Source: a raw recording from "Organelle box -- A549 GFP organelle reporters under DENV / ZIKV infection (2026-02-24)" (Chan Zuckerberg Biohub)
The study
Live human lung adenocarcinoma cells (A549), each well carrying one GFP-tagged organelle marker, were imaged in 3D every 6 h on a spinning-disk confocal, uninfected or after addition of dengue or Zika virus. The collection allows organelles and cell appearance to be compared between these conditions.

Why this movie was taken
It is one of nine fields from the dengue well (C6) with the PEX3 marker; comparable fields come from uninfected wells A6 and B6 and Zika well D6. It was not chosen for what it shows. Left: GFP-PEX3, marking peroxisomes, as a maximum projection that may not span the cells' whole depth, reduced in size, gamma 0.7, with fixed contrast; the brightest parts can saturate. Right: label-free phase, a single plane, reconstructed from brightfield. Scale 0.352 µm per pixel. Only four frames, at 0, 6, 12 and 18 h after the first; filming began a few hours after virus was added, exact delay and dose not given. No channel reports which cells are infected. Cells can move, divide or detach unseen between frames. Bleaching, drift and focus are uncorrected, and fields of one well may overlap and are not independent replicates.

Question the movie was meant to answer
Do the amount, brightness or distribution of the peroxisome marker, or the number, shape and appearance of the cells, change over 18 h in a dengue-exposed well, and would any change differ from that in uninfected wells?

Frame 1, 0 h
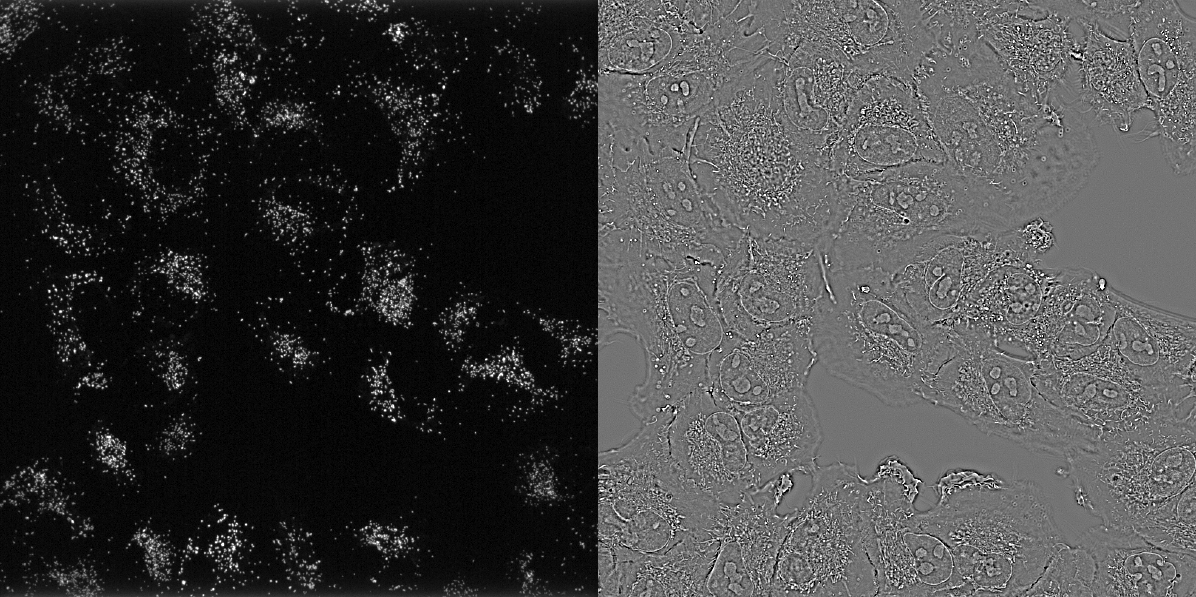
These A549 lung carcinoma cells carry GFP-PEX3, a membrane protein that, with its partner PEX19, inserts other proteins into the peroxisome membrane. Peroxisomes break down very-long-chain fatty acids, help make ether lipids, handle hydrogen peroxide, and carry some of the antiviral adaptor MAVS. Dengue virus replicates on remodelled ER membranes. In other work its capsid protein bound PEX19, and infected cells lost peroxisomes and mounted a weaker early interferon response. The experiment can therefore ask whether these organelles thin out, brighten or relocate, and whether the cells sicken.

At this point, a few hours after virus addition, the cells look largely healthy. They lie flat in a nearly continuous sheet with open gaps, their nuclei show distinct nucleoli, and several extend thin or ruffled margins into the free space. One small, granular, rounded body at a gap edge may be a dying cell or debris, which is common in culture. PEX3 marks many separate puncta per cell, mostly gathered around or beside the nucleus with others scattered outward, as expected for intact peroxisomes. Density and brightness already differ between neighbours, probably through uneven expression or cell thickness, so this variation cannot identify infected cells. This frame is the baseline.

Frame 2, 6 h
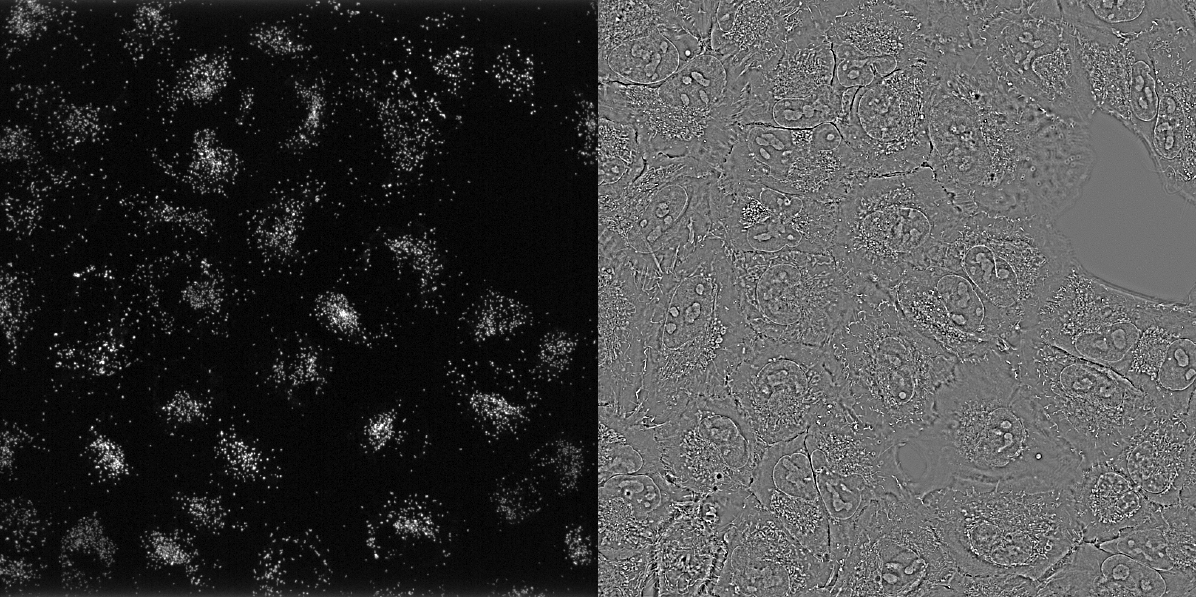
The cells have mostly closed the gap that crossed the middle of the sheet. Cell bodies with nuclei now occupy that space, leaving an opening on one side and a small pocket beside a thinly spread cell. A549 cells probably did this by crawling on actin-driven lamellae and spreading, perhaps helped by divisions; six hours between frames hides the individual paths. The ruffled margins bordering the old gap are gone, as is the granular rounded body, whose fate was not seen. Continued spreading argues against widespread cell sickness so far.

PEX3 still marks many separate puncta, mostly beside or around nuclei, so there is no obvious field-wide loss of peroxisomes. The new puncta in the former gap came with the cells. A few cells carry dimmer, hazier PEX3 signal; one near the lower edge looks thicker in phase, so some of its organelles may lie out of focus. Viral protein may still be scarce this early, but infection is unmarked, and uninfected wells would be needed to identify any dengue effect.

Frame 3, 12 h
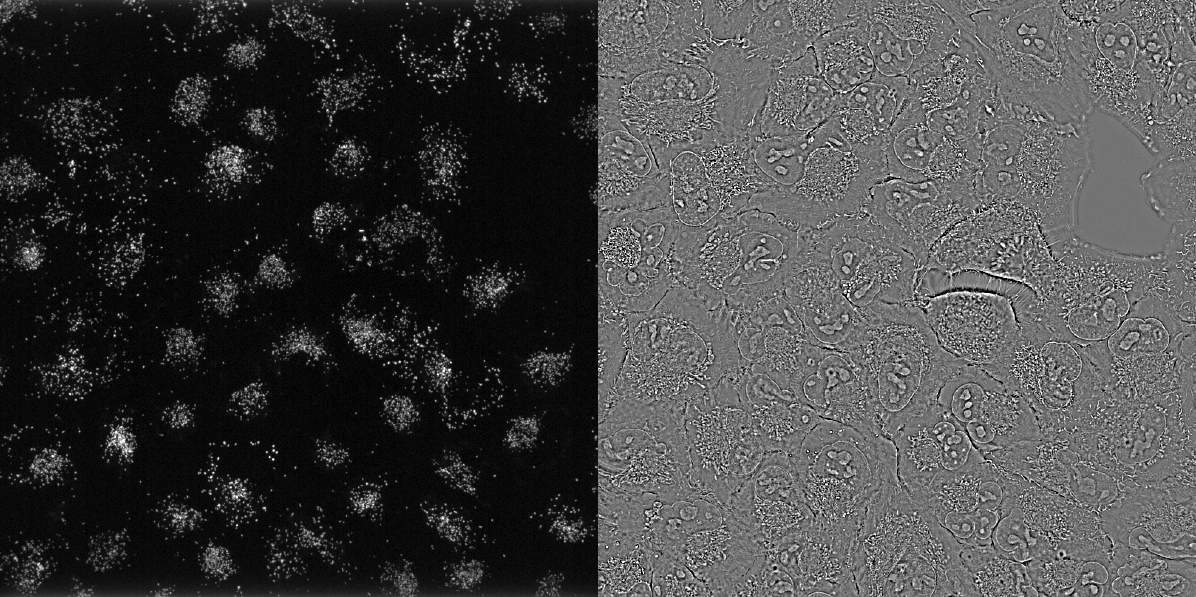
The sheet is becoming denser. More nuclei and separate PEX3 clusters now fit in the field, the small pocket beside the spread cell has closed, and the larger opening has lost about half its area. Division probably contributes, since some closely paired cells could be recent daughters, but no mitosis was caught and cells may also have moved in. Continued packing without widespread rounding or detachment argues against general cell sickness.

The main change inside the cells is nuclear: many nuclei are now kidney-shaped or lobed around a compact granular zone, where only a few were notched before. PEX3 puncta crowd into the same zones, forming smaller, rounder juxtanuclear groups with fewer outliers. As spread cytoplasm shrinks, organelles packed around the centrosome probably press on the nucleus. Flaviviruses gather ER into large perinuclear replication compartments in other work [PMC10754076], but neither signal here identifies ER or virus.

Two thick neighbours are separated by a new slit crossed by fine strands, probably retraction fibres or remaining adhesions under actomyosin tension. They may have pulled apart, or be respreading daughters; neither needs infection. A few cells keep sparse, bright peripheral peroxisomes, and no field-wide loss is evident.

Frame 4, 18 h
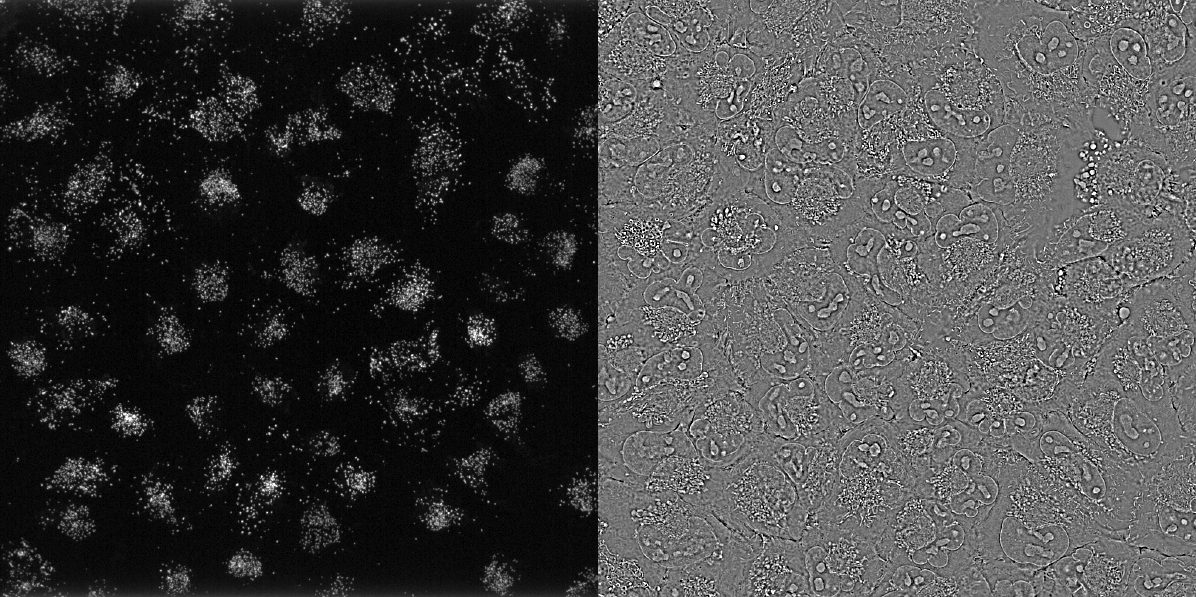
The A549 cells have almost finished closing the sheet. Thin lamellae and cell bodies now cover most of the last opening, leaving only a small pocket, and the slit between the two neighbours is gone. Cells therefore covered that space again, probably by spreading and re-forming contacts, though whether the same two cells rejoined was not seen. Nuclei are packed more closely, so division probably still contributes, though none was caught.

Most nuclei with a clear outline are now indented, and some have several lobes around a granular zone. This extends the change seen at 12 h. Uninfected fields at 18 h also contain such nuclei, though fewer in less dense sheets, so the shape alone is not a sign of dengue.

PEX3 still marks discrete puncta in most cells, chiefly in compact groups in these juxtanuclear zones, while a widely spread region keeps them scattered. This contrast supports crowding as one cause of compaction. A few cells have sparse or dim puncta, but dim cells were present earlier, so peroxisome loss cannot be inferred.

Coarse, refractile granules stand out in a cell beside the pocket and in a few others. They could be lipid droplets, vacuoles or stress-related vesicles; uninfected cells carry similar ones. This field shows no obvious peroxisome loss or widespread cell death.

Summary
These A549 cells crawl, spread and probably divide to fill free surface, while their peroxisomes, marked by GFP-PEX3, are redistributed within whatever cytoplasm is available, probably by microtubule transport, as in other mammalian cells [PMC5888202]. At 0 h the flat cells bordered wide gaps with thin or ruffled margins, and many peroxisomes lay around nuclei or farther out. By 6 h cells had filled most of the central gap. By 12 h nuclei were denser, many curved around granular cytoplasm, and a strand-spanned slit lay between two neighbours. By 18 h that slit was gone, only a small pocket remained, and nuclear lobing was commoner still. Division was never caught. Peroxisomes remained discrete, but from 12 h many cells held them in compact juxtanuclear groups, in the granular zones the nuclei curve around, while a spread region kept them scattered. Crowding could cause this, and uninfected sheets compact their peroxisomes as they fill. Dengue-driven ER remodelling could add to it, because flaviviruses concentrate ER in perinuclear replication compartments [PMC10754076], but no channel shows virus or ER here.

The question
Yes, peroxisome distribution and cell appearance change over 18 h; but nothing here is clearly specific to dengue. Puncta spread widely at 0 h become compact groups in many cells by 12 and 18 h. Resolved puncta rise by about a fifth and total PEX3 signal by about a quarter as visible nuclei go from about 30 to over 50, so there is no field-wide loss. The typical punctum hardly changes in brightness; the brightest tenth dims by about 15%. Three uninfected fields from two wells do much the same: gaps fill, PEX3 signal rises by a third or more, groups become more compact and the brightest puncta dim by 12-18%. Puncta per group gave no difference that held across ways of counting. Crowded groups hide puncta, and bleaching, focus and thickness limit any reading of PEX3 amount. Widespread rounding or detachment is absent, which does not mean absence of infection. The dengue fields share one well and this field began denser than the controls, so a subtle effect remains open.

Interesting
1. Most nuclei are oval at 0 h, but many are kidney-shaped or lobed around a granular zone by 12 h and most are indented by 18 h. Flavivirus compartments form beside the nucleus, and the Zika one can ring the centrosome [PMC8699624], so such a body might indent it. Uninfected fields at 18 h also contain lobed nuclei, in perhaps a third of cells, most often where cells are dense; crowding or a centrosomal organelle cluster is therefore enough. I am fairly sure of the shape change, unsure of any dengue share. Score nuclear shape blind in density-matched fields, then stain for dengue NS3 or double-stranded RNA and ER.

2. Coarse refractile granules stand out at 18 h, most clearly beside the last pocket. They could be lipid droplets, vacuoles or lysosomes. Similar granules occur in uninfected cells, so they are no infection marker alone. Their presence is clear, their identity unknown. Stain with BODIPY and a lysosome marker, alongside viral antigen.

3. The slit at 12 h, spanned by strands and gone by 18 h, suggests tension opened a contact that later closed. Uninfected cells also show strand-spanned gaps. That the space closed is certain; that the same two cells resealed, and how, is a guess. Image E-cadherin and actin every few minutes, with and without a myosin inhibitor.

